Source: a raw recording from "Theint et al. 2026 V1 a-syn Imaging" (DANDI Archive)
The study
Lewy body dementias involve alpha-synuclein aggregates in cortical neurons and impaired visual perception. The authors injected primary visual cortex (V1) of Thy1-jRGECO1a mice with alpha-synuclein pre-formed fibrils, which seed aggregates, or a control solution, and imaged the awake mice through a cranial window over the following months.

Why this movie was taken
It is one of many recordings collected to compare spontaneous and visually evoked activity. Mouse 641, awake and head-fixed, 2 months after injection; fibrils or control is not stated. Two-photon imaging of upper-layer V1. jRGECO1a brightens when neurons and their processes fire; it does not report aggregates. Left: fluorescence. Right: same field, dF/F over each pixel's 30th percentile in this clip, 0% black to +73% white, smoothed; faint flickering grain is photon noise. By protocol, gratings in one of 8 directions drift for 1 s, then 3 s gray, shown to the opposite eye; onsets and directions are not in the file. Excerpt of raw frames 241-840 of 1500 (10 Hz), 4 averaged per frame: 150 frames, about 0.4 s apart, 0-59.6 s. Pixels 1.1 µm. Rigidly aligned; motion in depth remains, bleaching uncorrected. The recording was not chosen for its content and may be uneventful.

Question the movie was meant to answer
What activity do V1 neurons show while gratings are presented, and does it differ between fibril- and control-injected mice?

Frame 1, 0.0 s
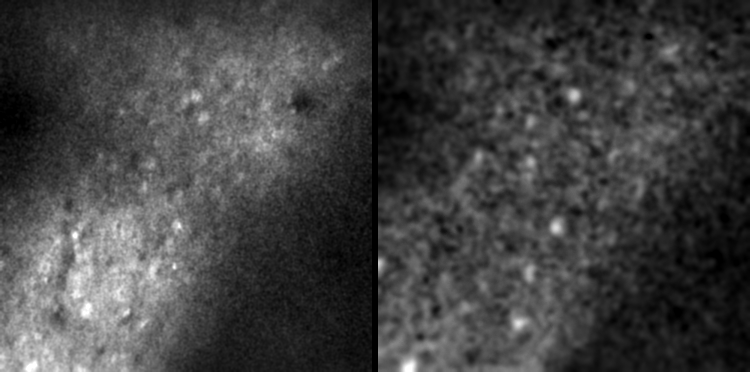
Upper-layer V1 is broadly active here: dF/F is raised over most of the field, by about 24% in the brighter of the two patches, and only a few scattered compact sites rise above that glow. So general a signal mostly reports calcium in the neuropil, the mesh of dendrites and axons, where many processes are active together. The compact sites are about the size of a cell body after smoothing, so they are probably individual neurons that have just fired. This frame is slightly smeared, as brain movement would cause, and a thick dendrite crossing the plane could look similar.

The labelled cells are mainly excitatory pyramidal neurons, as expected from the Thy1 promoter. When they spike, voltage-gated channels admit calcium, which binds jRGECO1a and brightens it; in Thy1 lines the somatic signal then halves within about 0.1-0.2 s, measured under anesthesia [PMC6181368]. The small dark gaps are probably vessels or unlabelled cell bodies, while the broad dim flanks may reflect overlying vessels or poor optical access, so silence there says little about the neurons.

In mouse V1, many neurons prefer particular grating directions, and neighbours often differ, so each stimulus should recruit a scattered subset. The experiment asks whether seeded alpha-synuclein aggregates alter this activity. Without stimulus times, this activity could be evoked or spontaneous, and nothing here identifies the injection.

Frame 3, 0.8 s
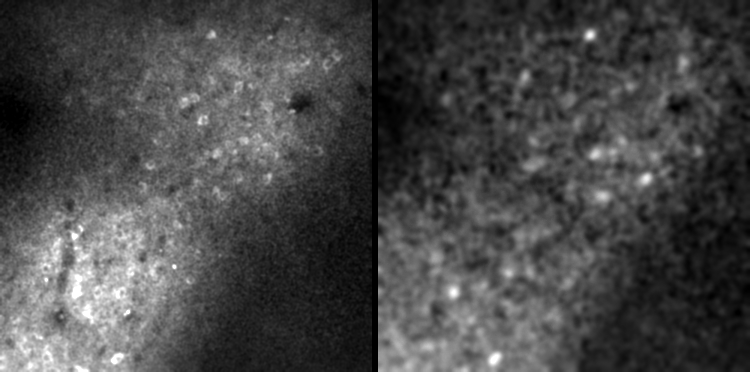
V1 is still in a broad bout of activity, and single firing neurons now separate from it. The neuropil of the brighter patch is highest at 0.4 s, about a third above baseline, and still high at 0.8 s, as expected if many dendrites and axons are driven together.

The clearest single-cell event is at the edge of the upper patch, below the round dark gap. This soma brightens sharply by 0.4 s and falls to less than half by 0.8 s, a course that fits a short spike burst read by so fast an indicator. A site beside the elongated dark gap also rises by 0.4 s and stays bright at 0.8 s, while several somata nearer the round gap brighten only at 0.8 s. The recruited cells are therefore staggered, not switched on by a single change of focus.

Many somata now resolve as thin rings: cytoplasm around a dimmer nucleus, from which jRGECO1a is largely excluded. The main landmarks, including the gaps and several bright puncta, were already present but blurred at 0.0 s, so the end of a brief movement probably sharpened the picture, with perhaps a small change in depth. That makes the earlier sites less certain than these. A grating response cannot yet be assigned.

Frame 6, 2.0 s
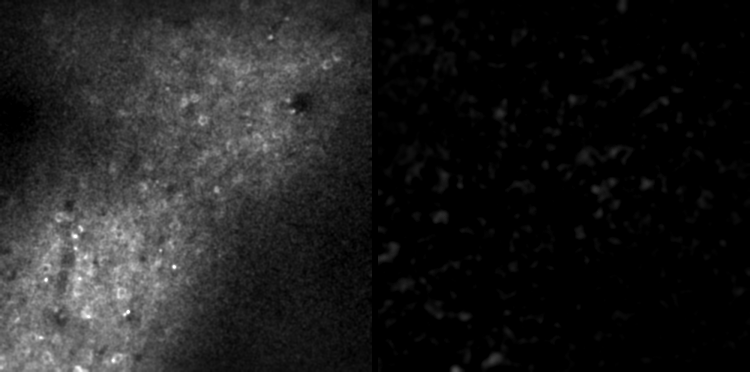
The first bout of activity ends as the neuropil falls quiet. Diffuse dF/F is still raised at 1.2 s, then collapses almost everywhere by 1.6 s and stays low at 2.0 s. Brightness drops by about a fifth in the lower patch and a tenth in the upper patch within 0.4 s. The small bright puncta keep their height above their surroundings across that step, so loss of focus does not explain it. Many dendrites and axons stopping together, with calcium cleared quickly, fits better. The dim flanks fall too, probably because they carry weak neuropil signal or scattered light from it.

Single cells wind down on their own time. One soma below the round gap dims from 0.8 s through 1.2 s and is nearly lost by 1.6 s, as calcium clearance would look. The paired rings near that gap remain visible with little dF/F, as expected of resting neurons still in focus.

The raised state lasted at least 1.2 s from the start of the clip. That is close to the duration of one grating plus calcium decay, but arousal or movement could also produce a single bout.

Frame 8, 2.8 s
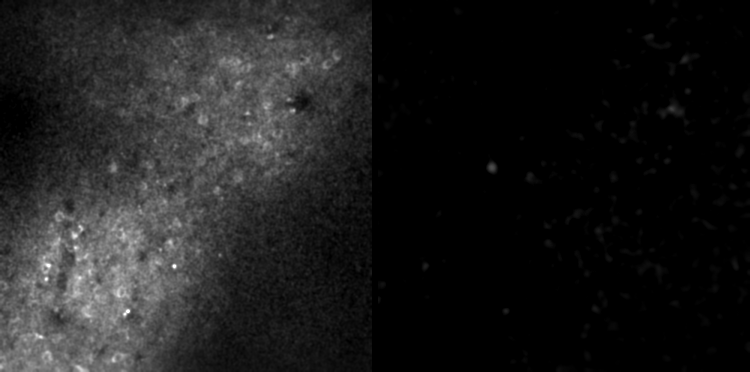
Most of the cortex stays quiet, and one probable neuron now stands out. In the dimmer tissue just above the lower bright patch, a cell-body-sized spot that was already faintly visible at 2.0 and 2.4 s brightens clearly by 2.8 s, while dF/F around it stays near baseline. A brief burst of spikes loading that cell with calcium would explain so local a rise. The rest of the tissue keeps the same rings and puncta, so a shift of the whole plane is an unlikely cause. With the neuropil quiet, the event is more likely spontaneous than part of a broad evoked response, though a late response by one cell cannot be excluded.

To the left of the elongated gap, a small bright spot appears at the edge of a ringed soma, with only a weak dF/F rise. It could be local calcium in a process, or a small structure near the edge of the plane.

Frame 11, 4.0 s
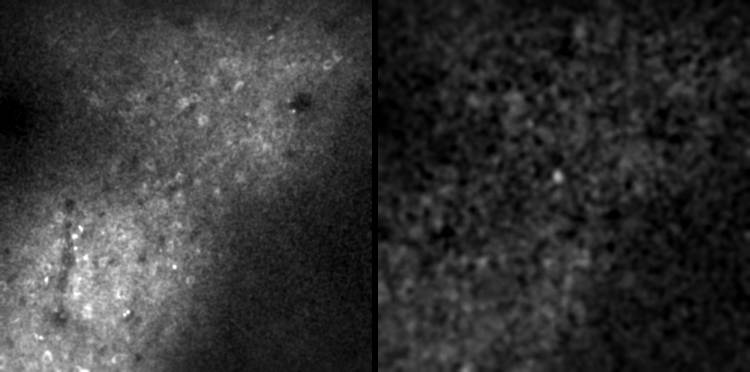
The neuropil of V1 becomes active again, about one grating cycle after the opening bout. Through 3.2 s it stays near baseline; by 3.6 s diffuse signal rises 10-17% across the field in one step, and by 4.0 s the lower bright patch climbs further. The small bright puncta keep the same height above their surroundings, so a change of focus is a poor explanation; many dendrites and axons firing together fits better. The timing makes a repeating grating response possible, but one return cannot separate it from arousal.

Between the two bright patches, a small soma-like spot appears by 3.6 s and is slightly brighter at 4.0 s, compatible with calcium building up over repeated spikes. A spot at the left edge peaks at 3.6 s and is lost by 4.0 s.

The probable neuron of 2.8 s has fallen to less than half by 3.2 s and is gone by 3.6 s. That is compatible with calcium clearance, because jRGECO1a signals in Thy1 mice can halve in about 0.1-0.2 s [PMC6181368]. Together with its gradual rise, it supports a brief firing event.

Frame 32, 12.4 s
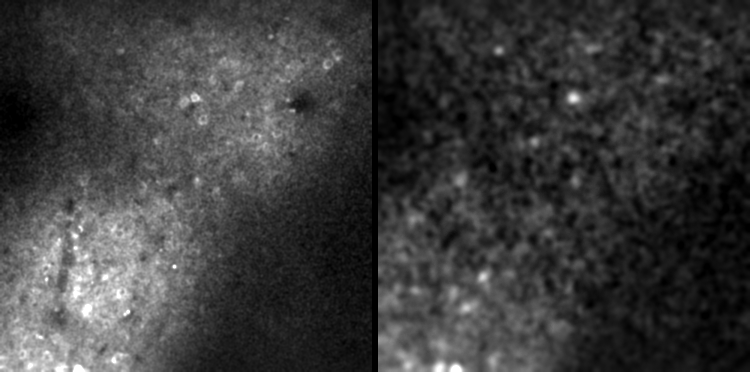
V1 now shows a rhythm: the lower patch is most active near 0.4, 4.4, 8.4 and 12.4 s, one bout every 4 s, which matches the grating cycle. Visual drive is therefore the leading explanation. Other rises fall between these bouts, at 6.4 s and 10.4-11.6 s, and are strongest in the upper patch and the tissue between the patches. Their timing is irregular, so spontaneous or arousal-linked neuropil activity is more likely there.

Different neurons join the two kinds of event. During the bouts, one soma near the lower edge stays bright from 4.4 to 5.2 s, then fades by 6.0 s. At 8.4-8.8 s two neighbouring somata in the lower patch stay bright and a third joins them, all lost by 9.6 s as calcium clears. Between bouts, several cells brighten at 6.4-6.8 s, including one between the patches that brightens again at 10.4-10.8 s. A soma in the lower patch flares at 11.6 s, is nearly halved at 12.0 s and is close to baseline at 12.4 s.

At 12.4 s a ringed neuron in the upper patch brightens strongly while its in-focus neighbour shows little dF/F. A shared depth shift should have affected both, so this is probably firing.

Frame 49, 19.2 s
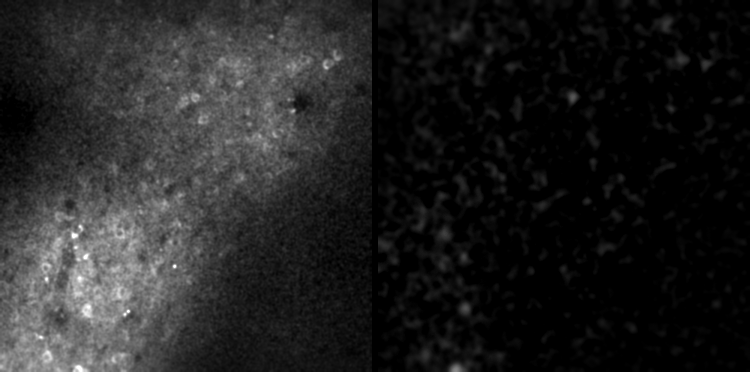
V1 is near baseline at 19.2 s after another evoked-looking bout and several firing neurons. The ringed upper-patch neuron of 12.4 s brightens further at 12.8 s, falls to about a quarter by 13.2 s and is near baseline by 13.6 s. As it falls, its neighbour flares at 13.2 s and drops in turn. Two adjacent cells peaking one after the other cannot come from one focus change; each probably fired a burst.

The lower patch is active again at 16.4 s, 4 s after its last bout. Three neighbouring somata stand out with it and stay bright through 17.2 s, while the neuropil around them is already falling. At least one of them also rose in the 8.4-8.8 s bout, so the response draws partly on the same cells. They are almost lost at 17.6 s, as a fast indicator would allow.

Other firing falls between bouts. The whole field rises in one step at 14.8 s, with the puncta unchanged, so broad neuropil activity is likely. At the lower edge of the upper patch, one soma is bright at 17.2 and 17.6 s, then gone by 18.4 s. Between the patches, a small site at 18.4 s is brief but had also brightened weakly at 11.6 s, so it is probably a neuron firing again.

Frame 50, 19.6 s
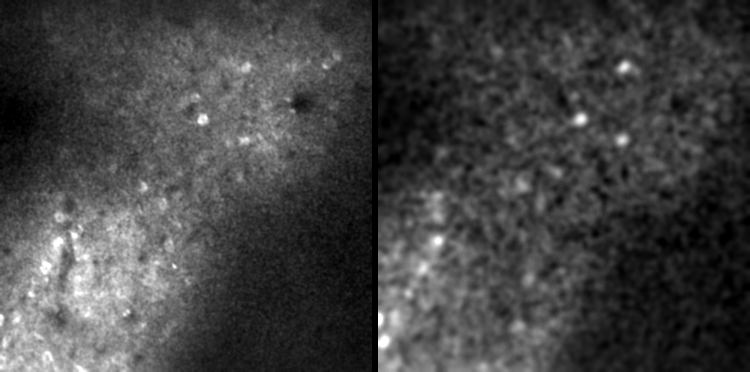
V1 enters another broad bout within 0.4 s, close to when the 4 s series of lower-patch activity is due. Brightness rises by about a quarter in the lower patch and a fifth in the upper one. A brief brain movement accompanies it: several bright puncta beside the elongated gap and in the lower patch dim by about a fifth, and small somata appear along the gap's left side. Neuropil activity probably makes most of the rise, because losing focus should not brighten the tissue, but which cells are visible is less certain in this frame.

The best candidate for real firing is a neuron in the upper patch that was already a faint ring at 19.2 s with little dF/F. It now brightens sharply while the two ringed cells just above it fade, as spike-driven calcium entry would do; it had also brightened at 6.4 s. Two more somata nearby brighten in the same step. These three scattered cells could be a sparse co-active group, but a shared depth shift would also synchronize them. Persistence or separate decay times would favour calcium.

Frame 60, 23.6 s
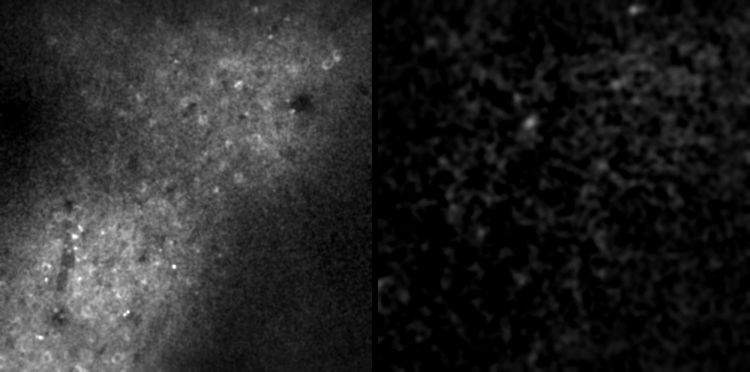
V1 winds down from a prolonged bout to its quietest state so far, while a few neurons still brighten singly. dF/F in the lower patch stays high through 20.8 s and is still raised at 21.2 s, falls sharply at 21.6 s and is almost absent from 22.0 to 22.8 s. From 20.4 s the elongated gap and puncta beside it stay sharp, so subsiding dendritic and axonal activity is the likely cause. The dim flanks fall less steeply, as weak neuropil signal or scattered light would.

The strongest single event is a soma between the patches, bright at 20.0 s and lost by 20.4 s. A ringed soma left of the gap, raised at 19.6-20.0 s, fades and then stands out again at 21.6 s; it halves by 22.0 s and loses its dF/F by 22.4 s while its ring remains visible, as calcium clearance would look. Another site, right of the gap, is bright at 20.4 and 20.8 s.

The 19.6 s trio does not end together: one member fades through 20.0 s, one returns at 20.4 s, and the ringed one drops by 20.0 s, then brightens modestly at 21.2-21.6 s. Those separate courses favour firing over one shared depth shift. At 23.2-23.6 s small sites left of that ringed cell brighten as weak signal returns to the upper patch.

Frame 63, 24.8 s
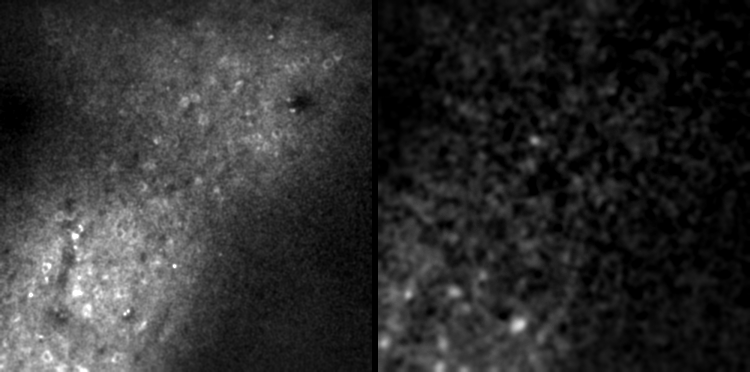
V1 produces another lower-patch bout, 4 s after the last was due, in which several neurons brighten one after another as the upper patch quiets. Weak dF/F returns across much of the cortex at 24.0 s, then concentrates in the lower patch by 24.4 s. Local dendritic and axonal firing would produce such a regional rise, and its regular timing supports visual drive. The bright puncta stay sharp, so a tilt or shift of the brain is unlikely to explain it.

Two somata flanking the gap's lower end stand out at 24.4 s and are still clearly visible at 24.8 s, when the neuropil is already falling; the right one is then dimmer in dF/F, consistent with early calcium clearance. A third probable neuron, beside the paired puncta, rises from faint to the brightest site by 24.8 s, as further spiking would look. Their staggered timing again argues for separate firing.

The 23.6 s site fades by 24.0-24.4 s. A separate soma just below it brightens at 24.4-24.8 s; it also rose near 0.4, 12.8 and 20.4 s, always with a bout, so it is a good candidate for a visually driven neuron.

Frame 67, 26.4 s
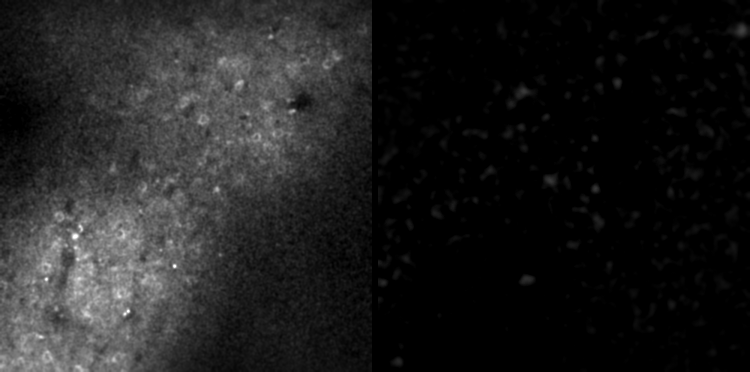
The cortex falls back to near silence while neurons fire singly rather than together. The neuron beside the paired puncta offers good evidence of real spiking: it is dimmer at 25.2 s and gone by 25.6 s, while those puncta stay sharp, so calcium clearance explains it better than focus loss. The lower patch's regional rise is lost by 25.2-25.6 s, probably as local dendrites and axons quieted after the bout.

Two other ringed neurons then become active candidates. One above the elongated gap stands out at 25.6 and 26.0 s, then loses most of its dF/F while its ring remains faintly visible. Another, in the upper patch, is a dim ring at 25.6 s, brightens sharply at 26.0 s as weak diffuse signal returns around it, and keeps only a trace at 26.4 s. So quick a fall is within the range of jRGECO1a in Thy1 mice after a short burst. Both cells fire in the interval between lower-patch bouts, so they are more likely spontaneous than driven directly by a grating.

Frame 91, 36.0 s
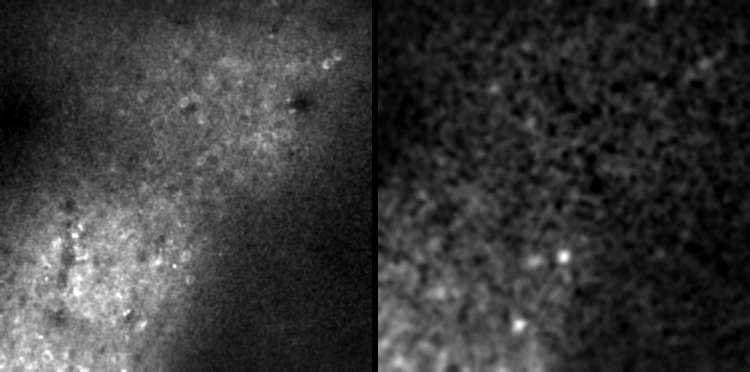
V1 keeps to its 4 s rhythm, and part of the same neuronal set returns with it. The lower patch is active near 28.4 s, again at 32.4-32.8 s, and is rising once more at 36.0 s. Weaker rises, such as 27.2 s and 35.2-35.6 s, fall before the bouts and favour the upper patch, including the paired rings near the round gap.

The 28.4 s bout gives the clearest group so far. Two neighbouring somata right of the elongated gap are bright at 28.4-28.8 s, joined at 28.8 s by one above the gap. One of the pair fades by 29.2 s while the others last longer, in nearly quiet neuropil, so they have separate calcium courses. One of the pair fires again at 32.4-33.2 s beside a different partner, with a third soma near the paired puncta. All are lost by 33.6 s.

At 36.0 s only the third is bright again. Such partial overlap is what tuned cells would show if successive gratings differed in direction, though variable responses could do the same. A soma at the lower patch's right edge is distinct at 35.2 s, slightly dimmer at 35.6 s and brightest at 36.0 s, as renewed spiking adding calcium would look.

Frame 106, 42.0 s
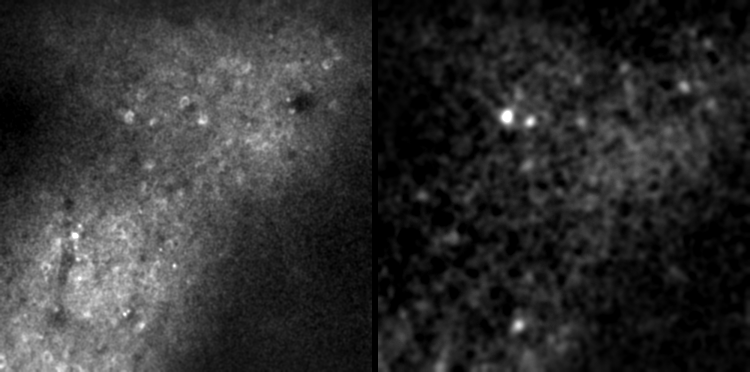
V1 goes from near silence at 38.8-39.6 s into its next bout on schedule, 4 s after the 36.4 s peak. Diffuse signal in the lower patch jumps by about a quarter at 40.4 s. The brain also moves: bright puncta lose about a quarter of their height at 40.4 s and have not recovered by 42.0 s. The displacement cannot by itself explain the bout, but it may change which cells are seen.

Calcium-like decays occur while the displacement is steady. The strongest is the soma at the edge of the upper patch below the round gap, brightest at 40.8 s, halved at 41.2 s and gone by 42.0 s; the same site led the bout at 0.4 s. Right of the elongated gap, another brightens abruptly at 40.4 s, shrinks at 40.8 s and is gone at 42.0 s.

Recruitment then moves on. The soma beside the paired puncta, bright at 36.0 and 37.2 s, returns at 41.6 s and is dimmer at 42.0 s, so it probably fires repeatedly. In the upper patch a ringed neuron at its left edge brightens sharply at 42.0 s beside one already raised at 41.6 s.

In the otherwise quiet interval, a soma between the patches fires at 38.4 s, as it did at 18.4 s.

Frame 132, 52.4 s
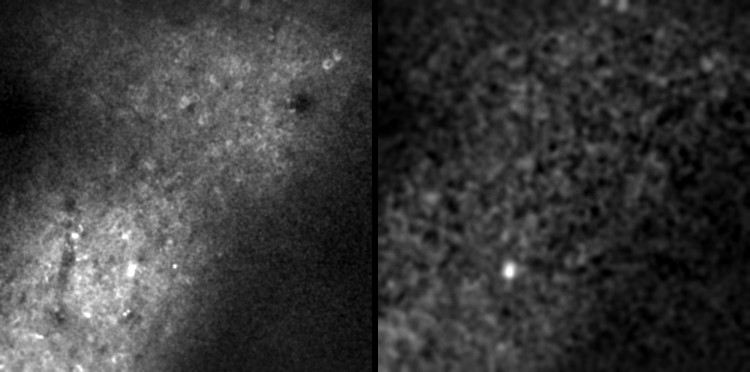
V1 passes through a weak bout at 44.4 s and a stronger lower-patch one at 48.4-48.8 s, and another begins at 52.4 s, keeping the 4 s rhythm. Between the bouts two upper-patch neurons give the strongest single-cell firing of this period. One at the patch's lower edge flares at 46.8 s, stays high at 47.2 s and fades through 48.0 s; another, near the round gap, rises at 46.8 s, peaks at 47.2 s and halves at 47.6 s. Their different courses in little-changed neuropil fit spike bursts, probably spontaneous ones.

At 48.4-48.8 s several somata around the elongated gap stand out over raised neuropil; one above them dims while others persist or strengthen, again with separate calcium courses. By 49.6 s dF/F vanishes even in the dim flanks while puncta stay visible, so the neuropil has quieted.

As weak signal returns, neighbouring upper-patch cells take turns: one already ringed at 50.8 s brightens at 51.2 s and is lost by 52.0 s. At 52.4 s a soma right of the gap brightens strongly with the new bout. Of the 42.0 s pair, the left cell drops at once and flickers until 42.8 s, while the right holds at 42.4 s and is gone by 42.8 s, so both probably fired.

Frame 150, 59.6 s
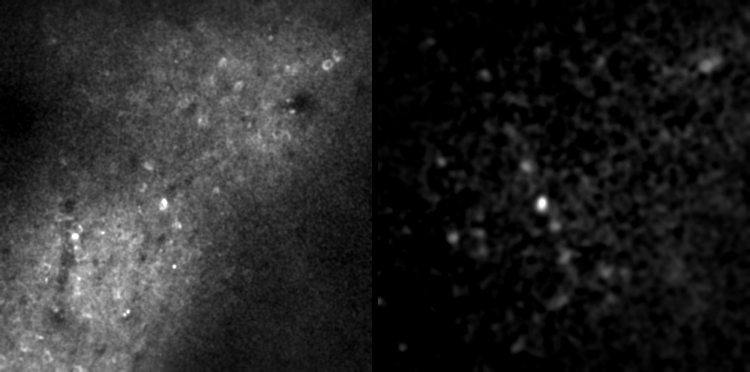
V1 ends the clip with sparse firing against falling neuropil, and one neuron between the patches dominates. The soma brightens strongly by 58.8 s, peaks at 59.2 s while diffuse dF/F falls from its 58.4 s level, and is still bright at 59.6 s, as a spike burst followed by early calcium clearance would look. It also fired at 18.4 and 38.4 s, each time between lower-patch bouts, so it is probably not driven directly by the gratings. Several weaker sites around it in the last frame may be neighbours beginning to fire.

Earlier, the 52.4 s neuron dims at 52.8 and 53.2 s and is gone by 53.6 s, a stepwise decay that supports calcium. A weak bout follows near 56.0-56.8 s, on the 4 s rhythm. A soma between the patches is bright at 56.0 s and lost by 56.8 s. One at the lower edge is bright at 56.8-57.2 s and much dimmer at 57.6 s, when another near it brightens and the neuropil is almost silent, so single cells still fire after the bout. At 58.4 s the lower patch jumps by a fifth, off the rhythm, with scattered somata in the upper patch; arousal is one possible cause.

Any fibril effect remains unresolved.

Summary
Calcium enters mainly excitatory V1 neurons when they spike, brightening jRGECO1a. Somata report single cells; diffuse signal reports the dendrites and axons between them. From 0 to 59.6 s, bouts of neuropil activity recurred every 4.0 s, strongest in the lower patch near 0.4, 4.4, 8.4 s and so on through 56 s, with an average peak about 22% above baseline and a weak response near 44 and 56 s. Each bout recruited a sparse, changing set of somata that mostly faded within a second, as expected of this fast indicator [PMC6181368]. Other rises and single-cell firing fell between bouts, most often in the upper patch and between the patches.

Brain motion does not explain the bouts. Bright puncta keep nearly the same height while the tissue around them brightens by 13-20%, and the plane is stable except for brief displacements, chiefly at 0.0, 19.6 and 40.4-42.4 s. Light leaking evenly from the monitor should add the same amount everywhere, but the lower patch gains far more than the dim flanks.

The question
Largely yes for activity; not at all for fibrils versus control. The 4 s rhythm matches the grating cycle, and it also appears in this mouse's 1-month grating recording but not in its 4-month recording before a black screen, so visually evoked activity is very probable. Several somata fire mainly with the bouts, and others between them. Onsets and directions are still missing, so exact latency and preferred directions are unknown. One mouse of unstated treatment allows no comparison.

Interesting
1. The set of active somata is most alike in bouts eight cycles (32 s) apart, more than shuffled bout order would give. Grating recordings from two other mice show the same eight-cycle repeat, and the two black-screen recordings do not clearly show it. The likely reading is direction-tuned ensembles and eight directions shown in a fixed repeating order. Confidence is moderate to high for the repeat, moderate for tuning, since the order is inferred. Check against the stimulus log.

2. One neuron between the patches fires at 18.4, 38.4 and 58.8-59.6 s, always during the quiet part of the cycle, and a neighbour fires near 6.8, 10.8 and 27.2 s. They could be spontaneous, linked to arousal, or responsive to the gray screen. Confidence is moderate for firing between gratings, low for the cause. Compare gray-only trials with pupil and running records.

3. The paired puncta and a lone punctum at the lower patch's right edge stay visible throughout and do not brighten with the bouts. They may be indicator accumulated in lysosomes, as known for jRGECO1a [PMC4846379], or autofluorescent lipofuscin; they cannot be called aggregates. Confidence is high that they are not spiking somata. Test with a second emission channel, then LAMP1 and phospho-synuclein staining.

